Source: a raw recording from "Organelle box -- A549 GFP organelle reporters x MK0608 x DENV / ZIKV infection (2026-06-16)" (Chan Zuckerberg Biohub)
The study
Live A549 human lung adenocarcinoma cells carrying one GFP organelle marker and one mCherry virus reporter are filmed in 3D on a spinning-disk confocal, with or without dengue or Zika virus, and with MK-0608 (an inhibitor of viral genome replication) or its solvent DMSO.

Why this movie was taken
It is one of 16 fields of well D4, Zika virus plus 30 µM MK-0608. The same marker was filmed with Zika plus DMSO and uninfected with either treatment. Fields of one well may overlap and are not independent replicates. Top left: GFP-SEC61B (endoplasmic reticulum), maximum projection that may not span the whole cell depth. Top right: label-free phase, one plane. Bottom left: mCherry pAL17, a Zika translocation sensor; from general knowledge, such sensors sit on the endoplasmic reticulum and move into the nucleus when cut by the viral protease. Bottom right: merge, GFP green, mCherry magenta. Four frames, at 0, 6, 12 and 18 h after the first; filming began a few hours after virus was added (exact time and dose not given). 0.353 µm per pixel; gamma 0.7, fixed contrast, bright parts can saturate. No bleaching, drift or focus correction. Cells can move, divide or detach unseen between frames.

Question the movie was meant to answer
In Zika-exposed cells given MK-0608, do the sensor's location, the endoplasmic reticulum or the cells change over 18 h, and if so in which cells and when?

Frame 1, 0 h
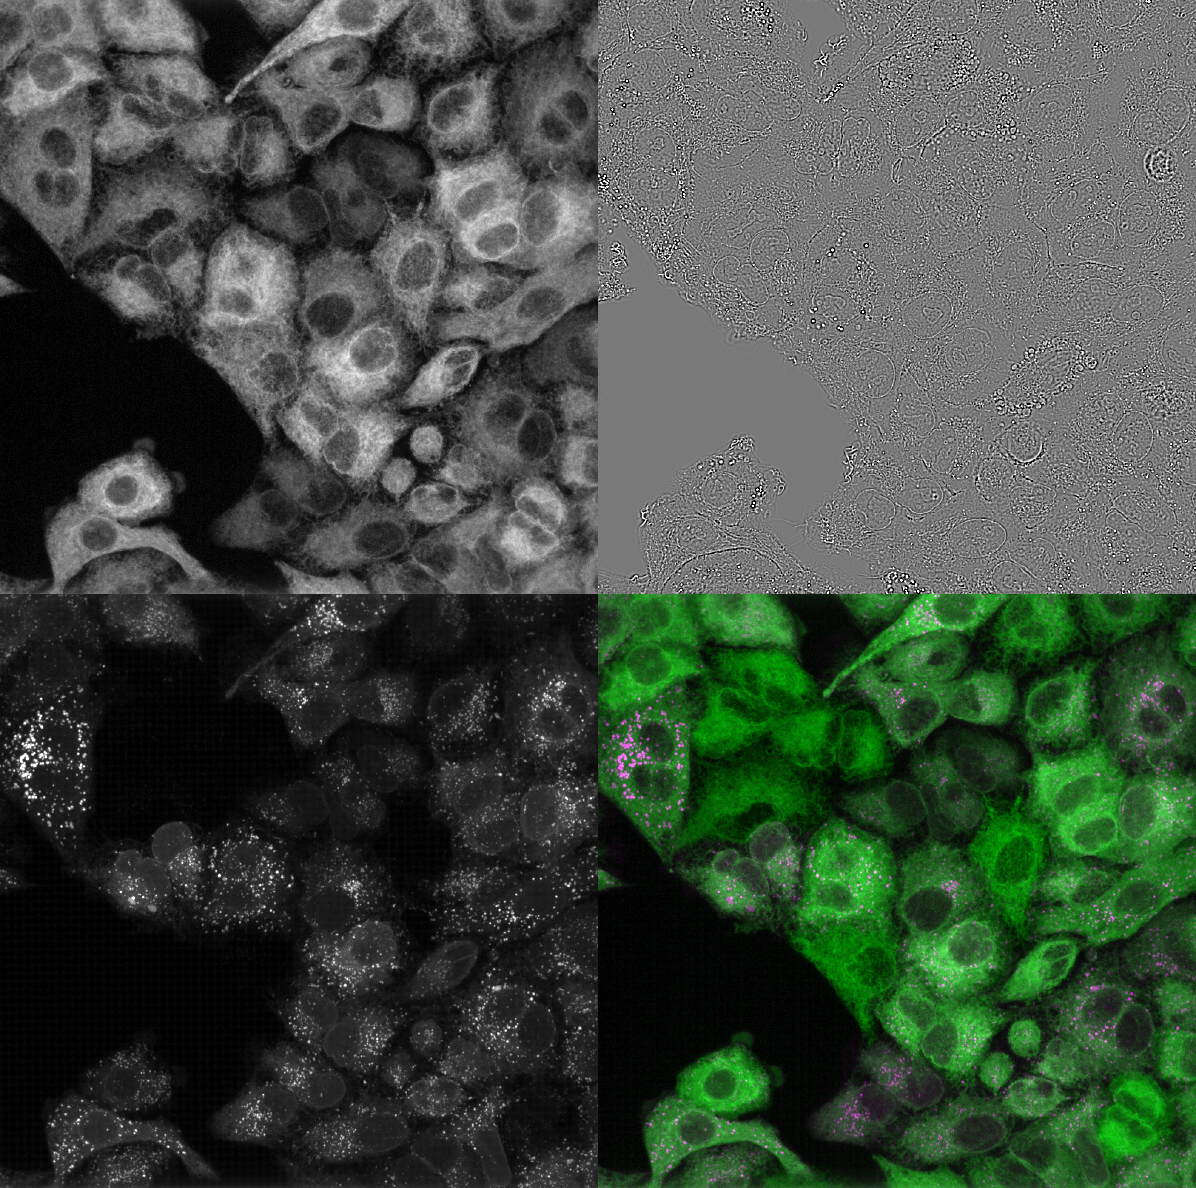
These A549 epithelial cells carry two readouts of the same organelle. SEC61B, part of the protein-import channel, marks the endoplasmic reticulum (ER), which is continuous with the nuclear envelope. Zika translates its genome there into one polyprotein, cut partly by the viral NS2B-NS3 protease, and builds replication compartments from ER membrane. That protease should also cut the pAL17 sensor, freeing mCherry to enter the nucleus. MK-0608, a nucleoside analogue, blocks genome copying rather than entry or first translation, so protease should stay scarce and the sensor cytoplasmic if the block holds.

At the start, the ER looks largely intact: SEC61B forms reticular networks and thin nuclear rims around dark nuclei, with no obvious large juxtanuclear ER mass. The monolayer is mostly spread beside a bare area, though a few small round bodies may be detached or dying cells.

The sensor is mainly cytoplasmic, as dim haze and bright puncta, which are probably lysosomal mCherry or aggregates rather than cleavage. A cluster beside the bare area has faint sensor signal over its nuclei, but overlying ER in projection or basal leakage could explain it. Several SEC61B-positive cells show almost no sensor, so they cannot report infection. No cell shows clear translocation yet, which does not establish that any is uninfected.

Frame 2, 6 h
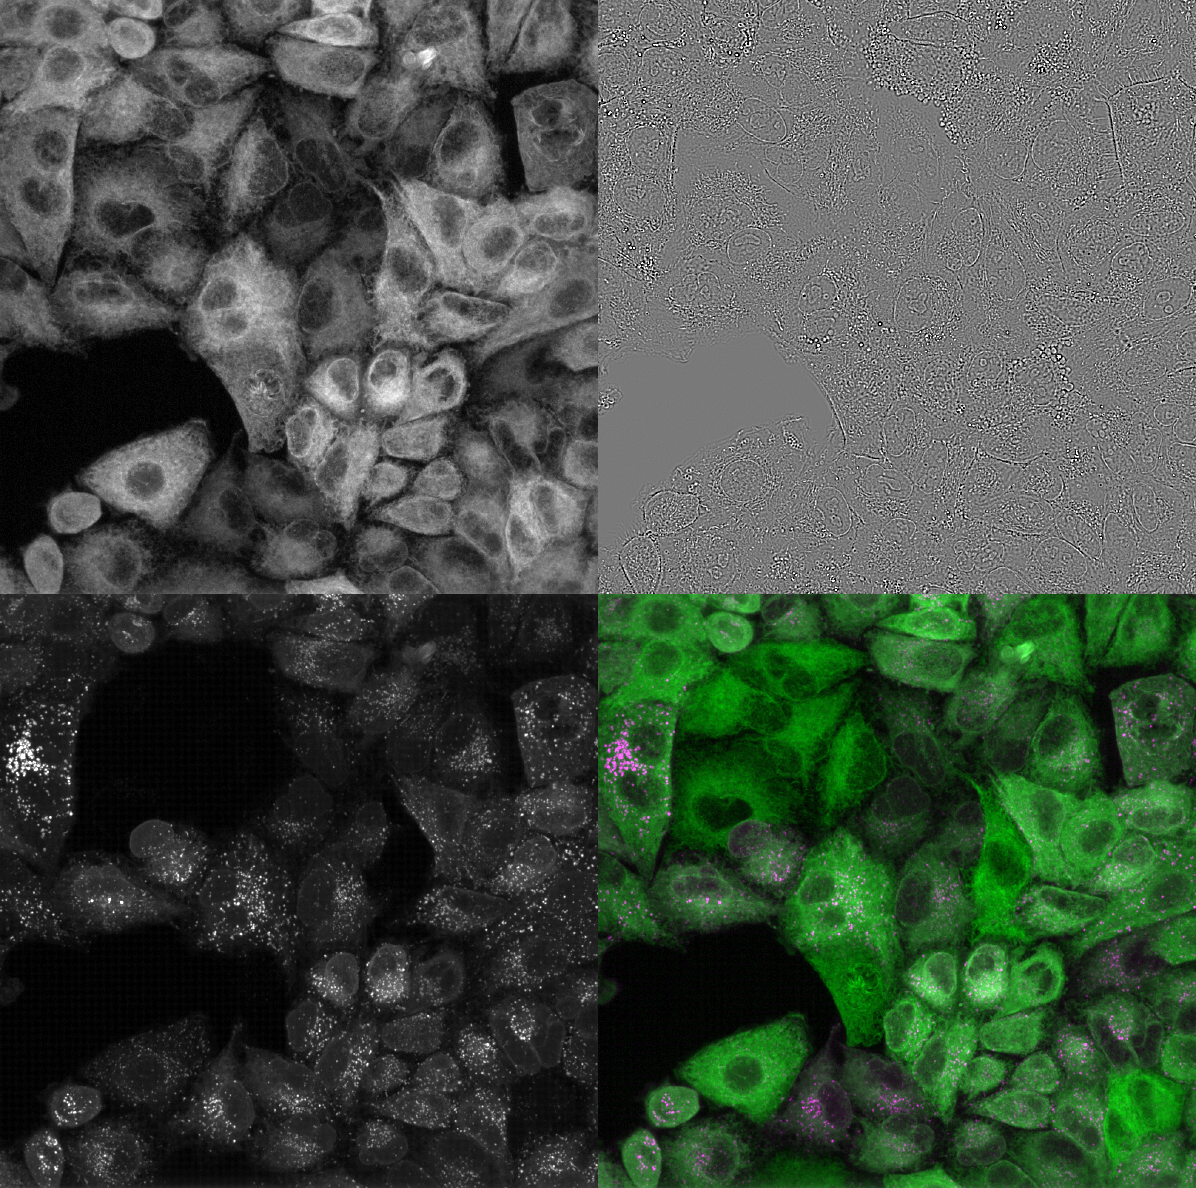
The monolayer is still growing and moving rather than collapsing. Cells have closed about half of the bare area (from roughly 14% to 7% of the field), and the blebbed cell on its far side has probably spread into the smooth, polygonal one now there. Several small, compact cells have appeared in pairs and groups, probably daughters that have recently divided, though six-hour gaps hide the divisions. The small round bodies I suspected were dying may have been such cells, since small nucleated cells now occupy that spot.

Two flat cells have lost their smooth nuclear outline. In a sensor-negative cell at the edge SEC61B forms a radiating pattern there; in a sensor-positive cell far from the gap, ragged SEC61B strands wrap two dark areas. Both are probably in mitosis, when the nuclear envelope breaks down into the ER; uninfected cells of this experiment show similar figures without rounding up. Elsewhere the ER keeps its network and nuclear rims.

The sensor remains mainly cytoplasmic and punctate, and faint signal over some nuclei has not clearly strengthened. A Zika field given only solvent is just as cytoplasmic at this hour, so the sensor cannot yet show whether the drug works. The ER says more: many cells of that solvent field already hold compact ER beside the nucleus, while few do here, as in uninfected fields. That fits restrained replication or less infection.

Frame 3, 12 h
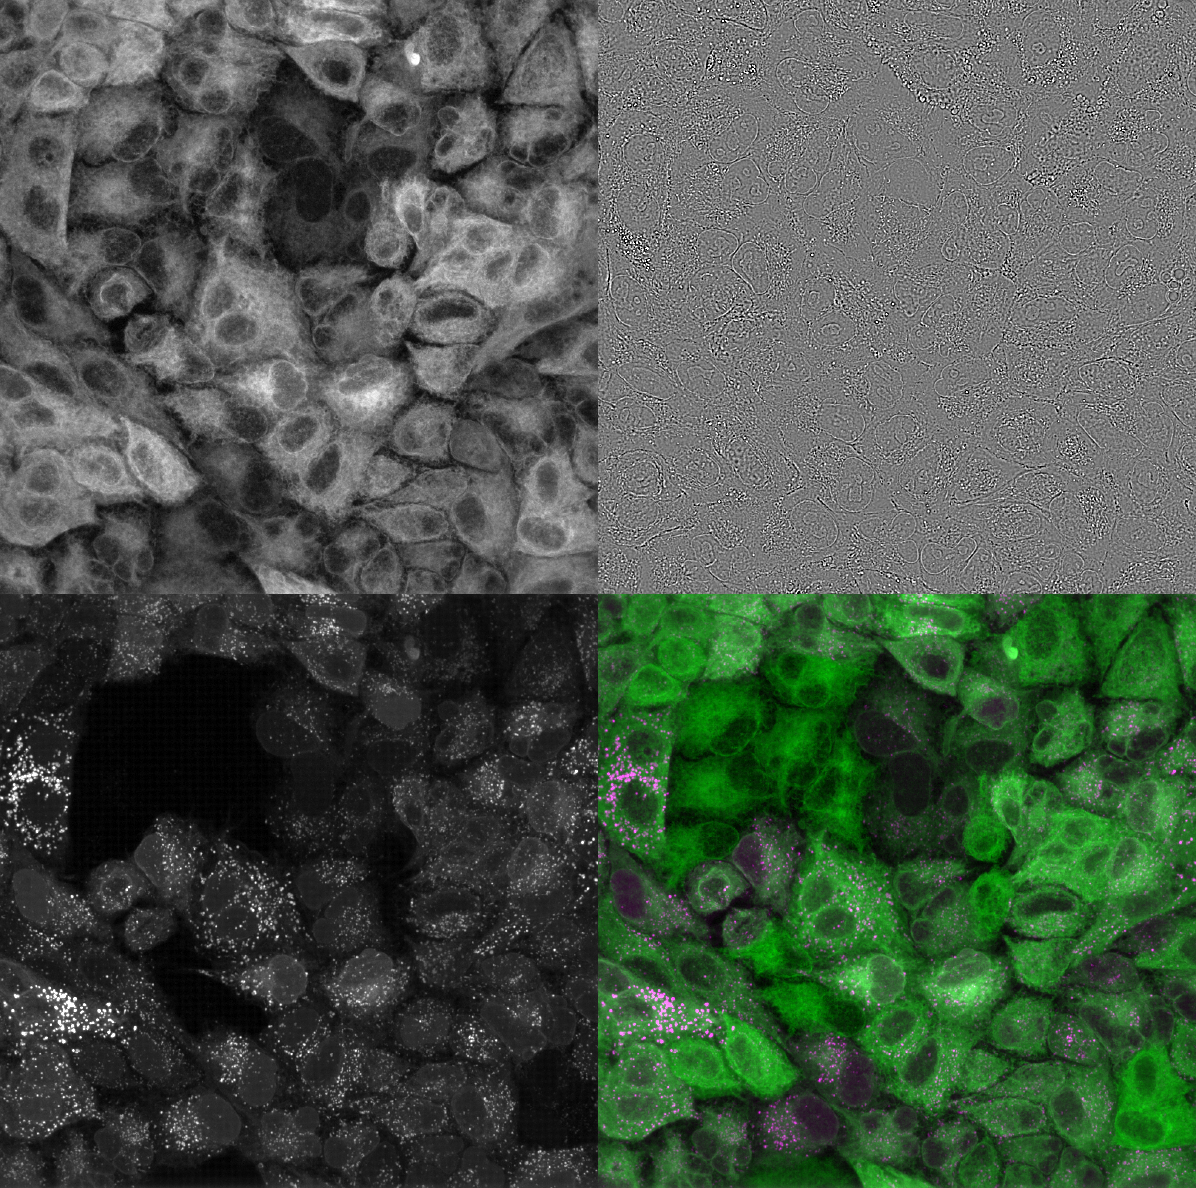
Sensor release is at most beginning. In a few scattered cells, some around the former gap and one near the dim-ER cells above, the sensor fills the nucleus smoothly and is now about as bright there as in the surrounding cytoplasm. SEC61B is low over several of these nuclei, so overlying ER explains the signal poorly, and uninfected nuclei seldom reach this level. Viral protease despite MK-0608 is the likeliest cause. Most nuclei still hold less sensor than their cytoplasm, and sensor-negative cells remain uninformative. In a Zika field given only solvent, many nuclei already outshine their cytoplasm at this hour, so the drug has probably delayed or reduced protease build-up here.

Two adjacent cells near the centre have dense SEC61B massed beside a nucleus, indented in one of them. In other flavivirus infections ER gathers like this around replication sites, but their nuclear sensor is still dimmer than the cytoplasm, and compact ER is no commoner here than in uninfected fields. Early infection and ordinary variation both remain possible.

Cells are probably still dividing. Two sensor-negative cells now lie where the edge cell with the disrupted nucleus stood, as its division would leave. Beside the former gap two small cells have rounded up, one with SEC61B ringing a dark centre and the other with a dark slit, which also suggests mitosis. The monolayer has closed the bare area, so widespread killing is not evident. Most cells retain reticular ER and nuclear rims.

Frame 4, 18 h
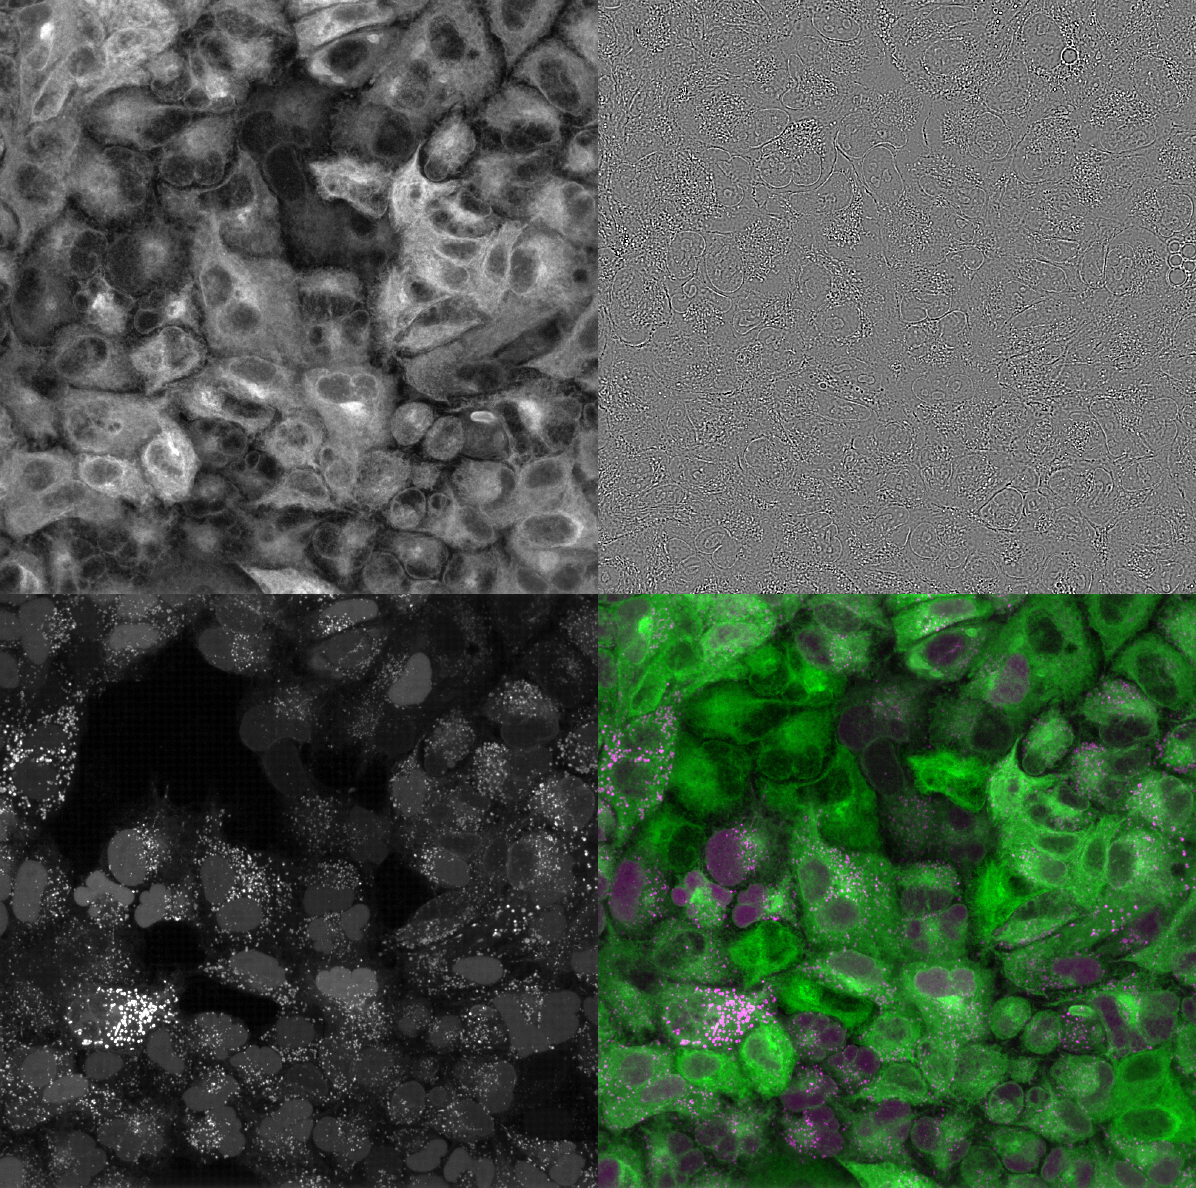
Protease activity now appears widespread, so MK-0608 has not prevented Zika protein production in this field. Many more cells, in most parts of the sensor-positive monolayer, have sensor-filled nuclei, often brighter than their cytoplasm: a strict count of smooth, bright nuclei rises from 2 at 12 h to 23. Uninfected fields, with or without the drug, have only a few at this hour, so leaky cleavage or crowding is an unlikely cause. A Zika field given only solvent reached this stage by 12 h and now has about 50, many much brighter, so the drug has probably delayed or reduced infection. Freed mCherry accumulates, so this records total cleavage rather than its current rate.

More cells have also gathered SEC61B beside the nucleus, as expected if replication membrane is growing. In dengue-infected cells a similar reporter enters the nucleus as perinuclear ER increases (PMC9640912). The two central cells keep their dense ER and now have clearly sensor-filled nuclei, one of them two-lobed or double. Beside the former gap, where two small round cells sat at 12 h, sensor-filled nuclear lobes surround compact bright ER. Expanding membrane could press nuclei into this shape, but faulty division is an alternative, and some uninfected cells have lobed nuclei too.

Heavily punctate cells are joining in: one beside the sensor-negative patch has gained about 60% more nuclear sensor since 12 h, although the most punctate cell shows no clear nuclear disc. Some sensor-negative cells have compact ER, so infection may extend beyond the reporters. The monolayer remains confluent, without obvious mass death.

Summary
Zika translates and copies its genome at the ER, reshaping that membrane, and its protease should release pAL17's mCherry into the nucleus. MK-0608 should limit new genomes and so hold protease down. At 0 h these A549 cells kept reticular ER, smooth nuclear rims and mainly cytoplasmic, punctate sensor; the faint signal over some nuclei also occurs in uninfected cells. By 6 h cells had closed about half of the bare area, compact cells had appeared, probably after division, and two flat cells were probably in mitosis, while sensor and ER stayed as in uninfected fields. By 12 h the monolayer had closed and a few scattered nuclei held as much sensor as their cytoplasm. By 18 h sensor-filled nuclei were widespread, and more cells had compact juxtanuclear ER or lobed nuclei. The likeliest account is that viral protease built up late in many cells despite the drug. The monolayer remained confluent, so cells that die or detach must be few or replaced.

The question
Largely answered for timing. The sensor relocates little or not at all by 6 h, in a few cells at 12 h and in much of the sensor-positive monolayer at 18 h. Compact ER becomes commoner than in uninfected fields only at 18 h, most clearly in the central pair and the lobed cells beside the former gap. Cells spread, probably divide, and show no obvious mass death. Uninfected fields, with or without MK-0608, show neither widespread sensor-filled nuclei nor this rise in compact ER, so Zika is the probable cause. A Zika field given only solvent had compact ER in many cells at 6 h and widespread nuclear sensor at 12 h, so MK-0608 probably delayed or reduced infection without stopping it. That comparison rests on one solvent field and one well per condition; two other fields of this well also rise late. Six-hour gaps blur onset and cell identity, and sensor-negative cells cannot report.

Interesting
1. Sensor-filled nuclear lobes surround compact ER beside the former gap at 18 h, where two probably mitotic cells sat at 12 h. Replication membrane may deform the nucleus, or division may have failed. Confidence: moderate for the shape, low for cause, since some uninfected nuclei are lobed. Film every 10 minutes with a chromatin marker, then stain lamin, double-stranded RNA and NS3, including uninfected cells.

2. In the solvent-treated Zika field, compact ER appears by 6 h, before nuclear sensor is obvious; under MK-0608 compact ER becomes common only at 18 h, with the sensor. Zika NS3 alone can gather ER beside the nucleus, even without protease activity (PMC13517270), so membrane may change before enough sensor is cut to see. Confidence: moderate for the order with solvent, low for cause. Film both readouts every 30 minutes in replicate wells and stain NS3.

3. Release is asynchronous between neighbours and the block is incomplete. In Vero cells 11 µM of this compound almost abolished Zika antigen (PMC4862633). Here cells may differ in viral dose or in converting MK-0608 to its active triphosphate, or later cells may be infected by earlier ones. Confidence: high for asynchrony, low for cause. Track cells, add neutralising antibody after entry, and vary drug and viral dose.

